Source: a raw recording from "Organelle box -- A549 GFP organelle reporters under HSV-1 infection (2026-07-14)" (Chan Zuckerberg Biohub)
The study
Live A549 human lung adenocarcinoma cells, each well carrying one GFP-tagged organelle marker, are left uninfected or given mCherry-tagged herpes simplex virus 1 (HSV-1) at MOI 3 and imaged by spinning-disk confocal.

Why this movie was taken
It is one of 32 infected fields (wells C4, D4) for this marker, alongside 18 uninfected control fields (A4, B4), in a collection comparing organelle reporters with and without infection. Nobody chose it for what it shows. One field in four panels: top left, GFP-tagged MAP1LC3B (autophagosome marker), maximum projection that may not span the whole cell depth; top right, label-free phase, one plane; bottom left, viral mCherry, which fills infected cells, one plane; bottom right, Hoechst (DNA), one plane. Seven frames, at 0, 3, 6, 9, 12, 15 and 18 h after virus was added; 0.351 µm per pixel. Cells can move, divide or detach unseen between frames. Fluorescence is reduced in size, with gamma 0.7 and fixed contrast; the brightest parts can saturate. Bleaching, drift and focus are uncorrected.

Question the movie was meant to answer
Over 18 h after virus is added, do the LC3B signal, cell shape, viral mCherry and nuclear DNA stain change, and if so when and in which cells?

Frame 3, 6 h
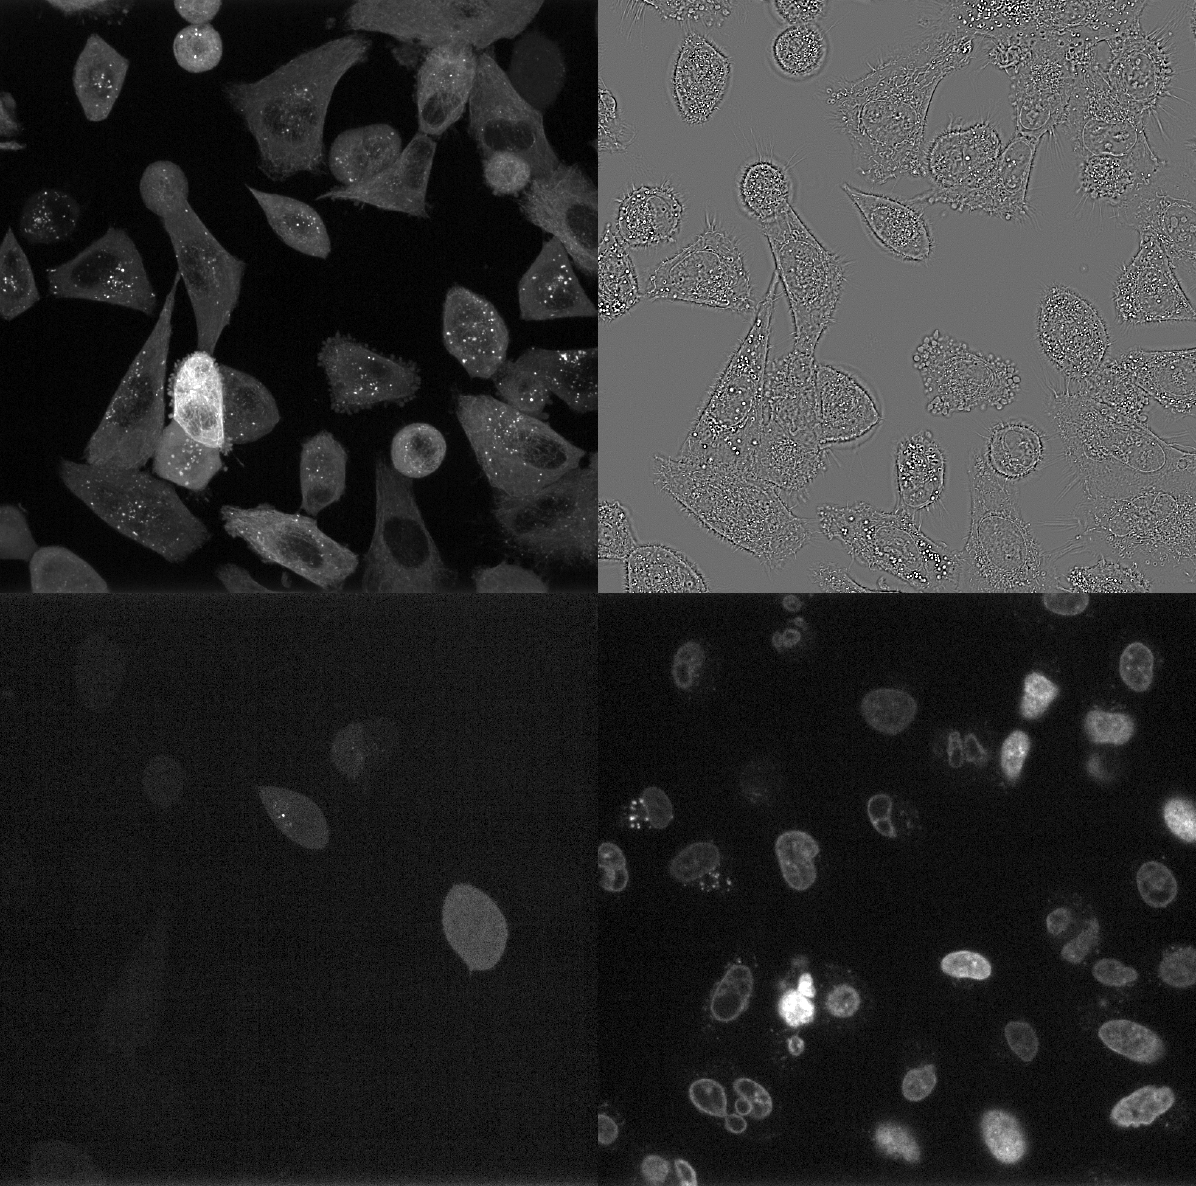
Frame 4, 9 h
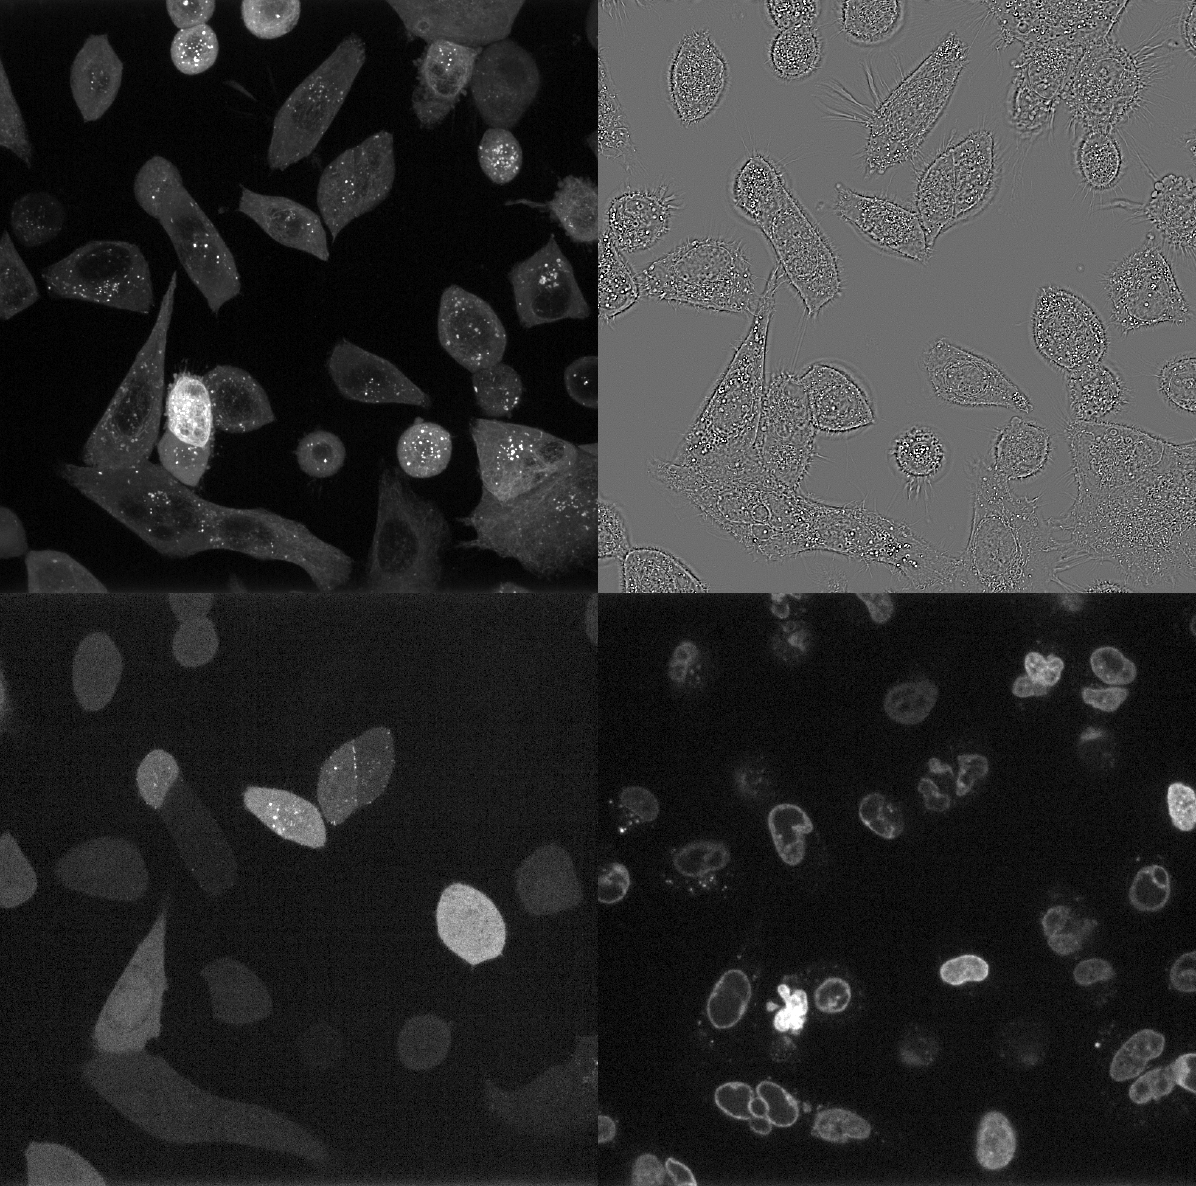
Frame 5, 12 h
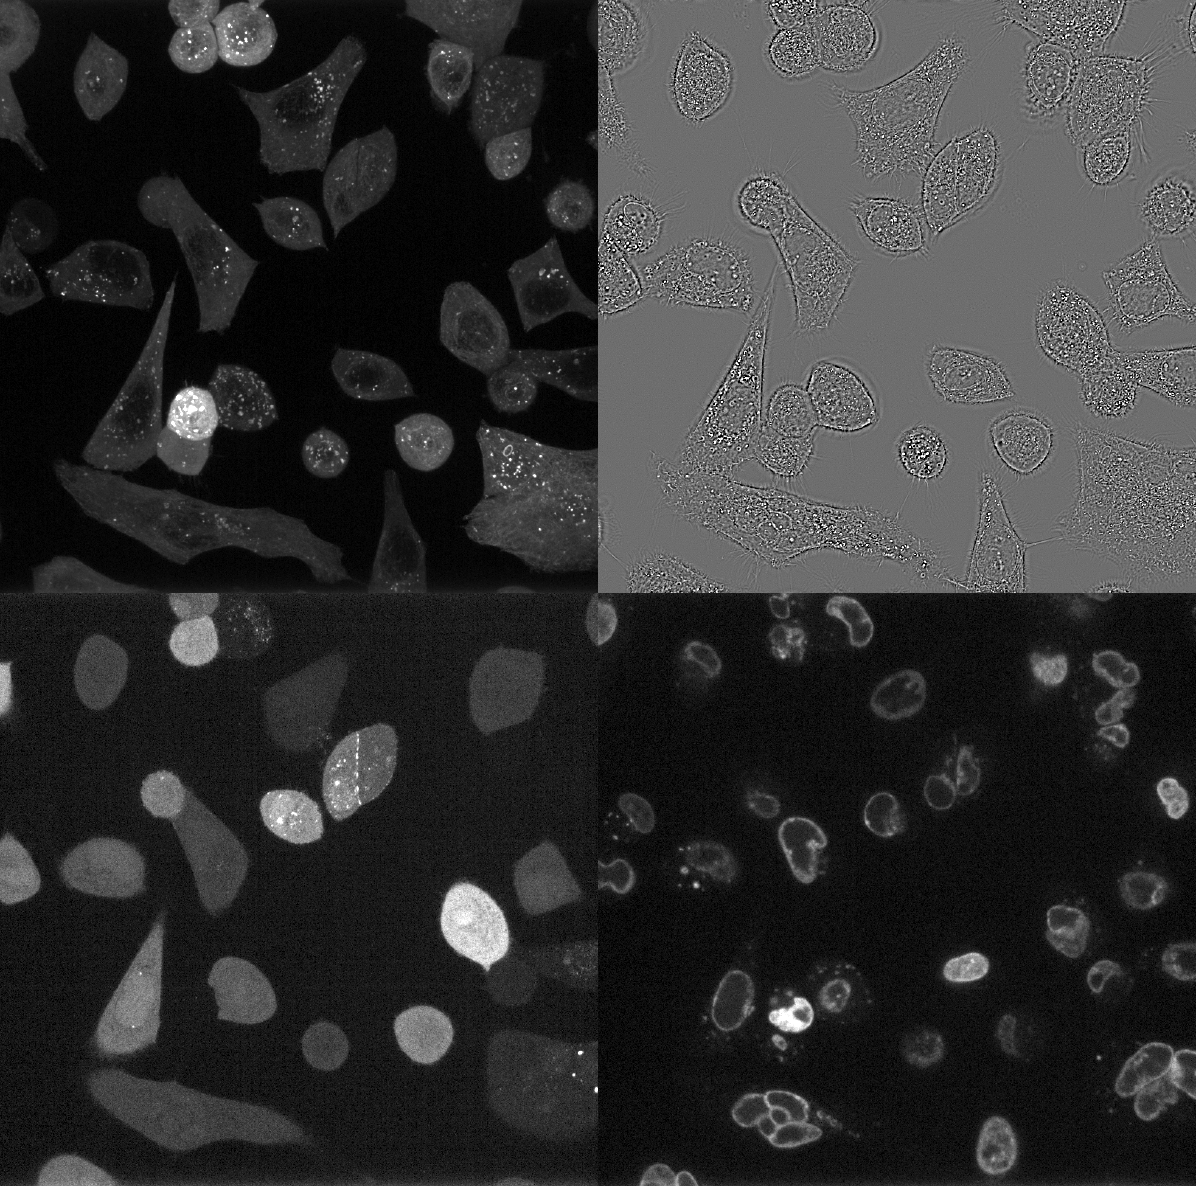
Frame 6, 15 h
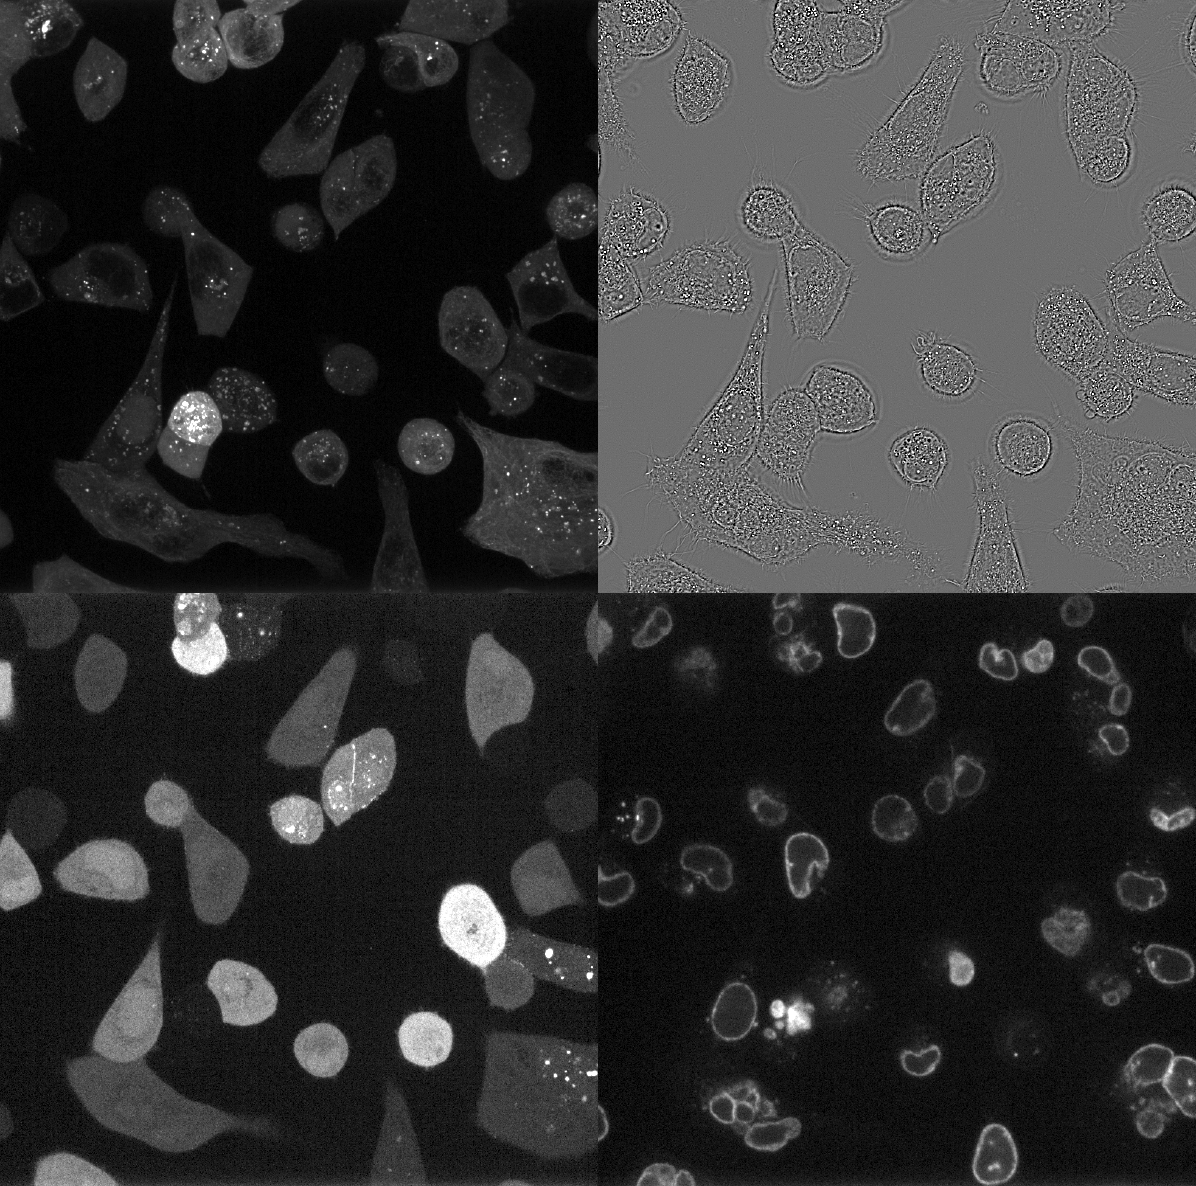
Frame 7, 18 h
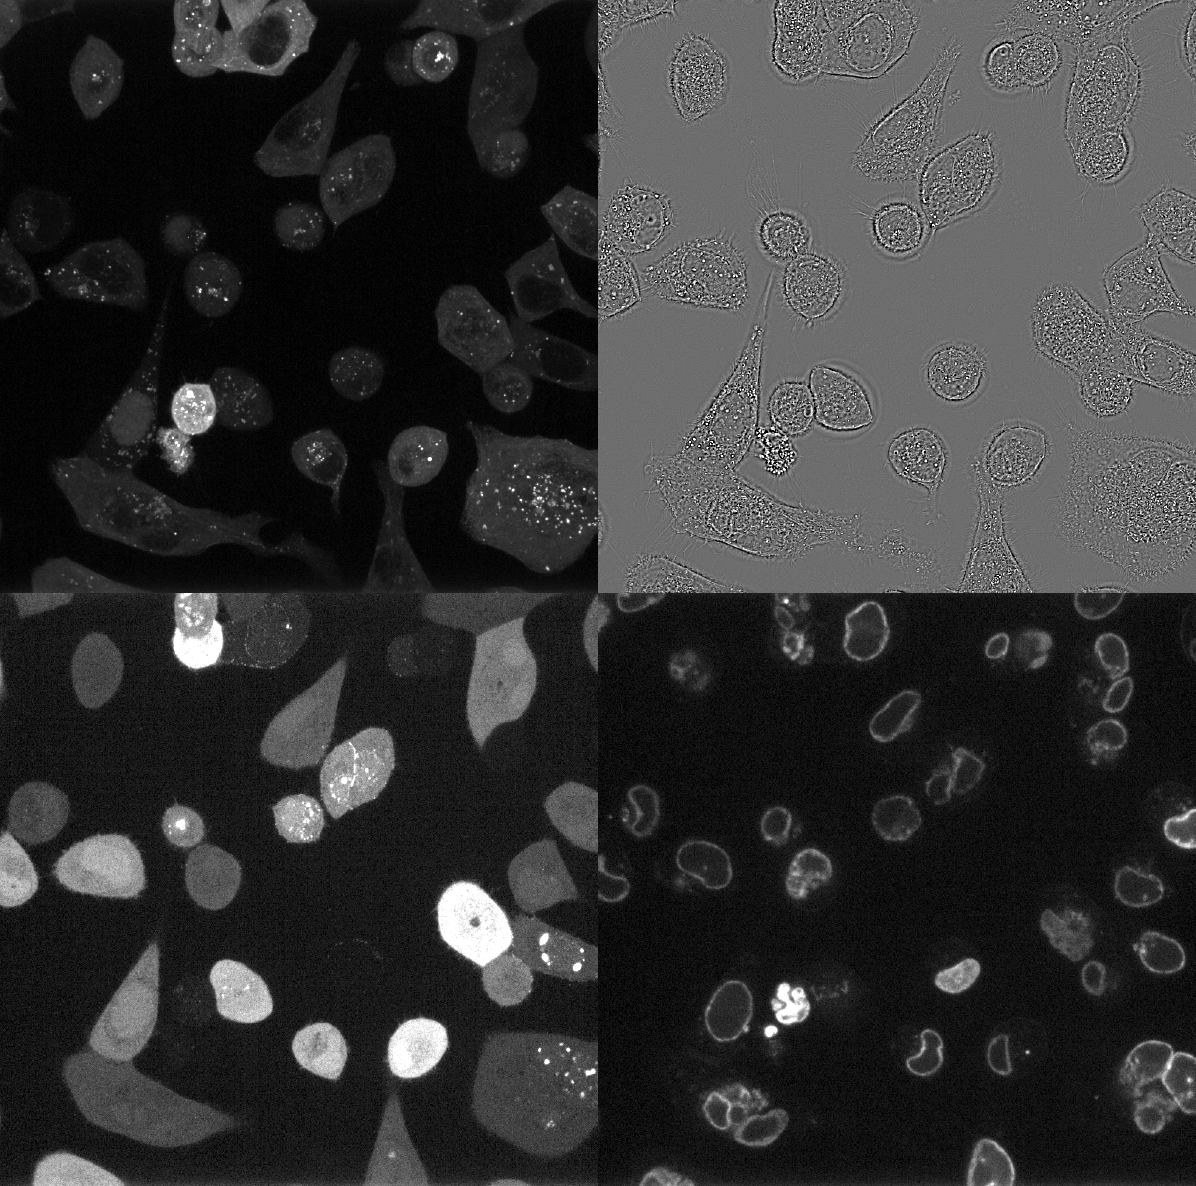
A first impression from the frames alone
LC3B signal moves from cytoplasm to nucleus in one infected cell that stays spread. Seen: nuclear LC3B is about a quarter of cytoplasmic at 0 h, half at 12 h, 1.7 times at 15 h and about three times at 18 h, with nuclear signal rising while cytoplasmic signal falls. The cell keeps its spread shape, so rounding does not explain it. Its mCherry outlines the nucleus without an equally obvious nuclear concentration. Known: LC3B can shuttle into and be held in the nucleus, and HSV-1 remodels the nuclear envelope. Inference: simple leakage should equalise a soluble protein rather than concentrate it threefold, so nuclear retention, blocked export or cytoplasmic loss is more likely. Similar late nuclei in single cells of two other infected fields make a one-off artefact less likely.

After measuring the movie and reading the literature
Autophagy marker turns nuclear late in herpes infection
In 3 of 50 herpes-infected lung cell nuclei measured at the end of four movies, all in cells still spread out, the autophagy marker LC3B went within three hours from darker to several times brighter in the nucleus than in the cell body; two rounded cells ended up the same way, and the cause is untested.

What decides the mechanism was not testable here: no matched-depth stacks, free-GFP control, lipidation mutant, photobleaching or blot. What follows is a confirmed pattern with an inferred cause.

The spread infected cell does what the first reader saw. Its nuclear-to-cytoplasmic GFP-LC3B ratio is 0.2-0.55 through 12 h, 1.8 at 15 h and 3.9 at 18 h. Radial profiles reverse: dark inside at 12 h, bright inside at 18 h, the bright zone ending about 2 µm inside the Hoechst edge, in the chromatin-poor interior. The cell stays spread.

Of 50 mCherry-positive nuclei in the last frames of four infected fields, five reach a ratio of at least 2. Three are spread cells that inverted within one three-hour gap, one each in the main field, C4_5 and D4_8. Two are rounded. D4_4 has none of 14. Two control fields show no switch; one dim cell is at 1.3-1.5 from the start. It is a minority event, and virus is an association, not a shown cause.

Could the data format produce it? GFP is a maximum projection, mCherry one plane. Thickness can inflate the ratio, and overlying cytoplasm can mask early exclusion, but neither readily reverses the pattern in a cell keeping its shape. Depths are unmatched, so GFP and mCherry ratios cannot be compared exactly.

Several measurements go against a simple move into the nucleus. More signal is lost from cytoplasm than gained in nucleus. Nuclear-area GFP rises across the switch in all three spread cells, but tops every earlier frame only in the target cell. One rounded cell only loses cytoplasmic signal. Viral mCherry is itself mildly nuclear, strongly so in D4_8, although that bias came before the GFP switch.

Equalisation alone does not give 3-5 fold. Blocked CRM1 export is disfavoured, since it did not shift EGFP-LC3 in COS-7, where the soluble protein is already 1.8-fold nuclear. I infer that late infection removes or releases cytoplasmic LC3B and weakens nuclear exclusion (HSV-1 dilates pores), with nuclear retention of what enters. Cytoplasmic loss alone and tag cleavage remain open.

The record has no paper. The nearest opened study finds no GFP-LC3 in HSV-1-infected nuclei, but at 6 h in fixed HOG cells. What is left as new is the abrupt late inversion in living cells. I did not find it in print, in a limited search without varicella-zoster work.

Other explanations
1. Mainly cytoplasmic loss with the nucleus spared, about 23%. For: total GFP falls; the rounded main cell shows exactly this (nucleus 84, 63, 59); late nuclear levels are below some early ones in two cells. Against: nuclear-area GFP rises 1.9-2.9 fold across the switch interval in the 3 spread cells, and before the switch the profile is dark inside.
2. GFP cut from LC3B, or a shift common to any soluble protein, about 17%. For: mCherry is itself mildly nuclear, and N/C 2-3 in the D4_8 cell and the rounded main cell. Against: EGFP alone is equally distributed in COS-7; mCherry bias in D4_8 was 2.05 and 3.13 BEFORE the GFP inversion and 2.17 after it. No free-GFP control.
3. Projection, thickness or overlap artefact, about 5% as the whole cause. It can exaggerate the ratio, because a thick nucleus next to a thin lamella looks brighter. The dim control cell (1.3-1.5) suggests, without proving, how large that effect is. It does not explain reversal in a cell that keeps its shape.
4. Specific CRM1 export block, about 5%. It did not shift EGFP-LC3 in COS-7, but leptomycin B raised nuclear LC3 in trabecular meshwork cells.

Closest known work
Nearest: PMC12294389 (opened, passages and captions). Polyclonal LC3B antibodies stain HSV-1-infected nuclei non-specifically; monoclonal antibody, GFP-LC3 plasmid and fractionation show no nuclear LC3B. Same: HSV-1, GFP-LC3. Differs: HOG cells, fixed at 6 h, MOI 40. Left as new: a live, antibody-free inversion in A549 at 12-18 h, in 3 spread cells. It is a contrast at a later time, not a refutation.
- PMC2843706 (opened, passages): EGFP-LC3 about 1.8-fold nuclear in uninfected COS-7, independent of CRM1. Steady state, no switch, no virus.
- PMC13622259 (opened, first part): nuclear LC3 in trabecular meshwork cells rises with leptomycin B or stretch. No virus.
- PMC6584977 (opened, passages): HSV-1 pore dilation and envelope impairment. No LC3.
- PMC9773396 and PMC7184752 (abstracts only): envelope permeability late in parvovirus infection and in apoptosis.
- PMC7790339 (abstract only): nuclear p62 stabilised by XPO1 inhibition in KSHV infection.

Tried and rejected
- Rounding as the explanation: rejected for the 3 spread cells, not for the 2 rounded ones.
- General dimming: in 12-18 h the other mCherry-positive cells of the main field fall from 83 to 59 in cytoplasm with median N/C 0.69-0.92, no inversion.
- Black-point clipping: background above zero.
- My first statement that the signal fills the Hoechst rim exactly: withdrawn after the radial profile.
- Lower automated threshold (N/C above 1.2 gives 10 of 50): rejected as a count because it includes small, out-of-plane or condensed nuclei.
- Mass balance: only indicative; the C4_5 mask includes neighbours.
- C4_5 tracking lost at frames 2-3; its 0 h match is not used.
- Varicella-zoster search: not run, search budget spent.

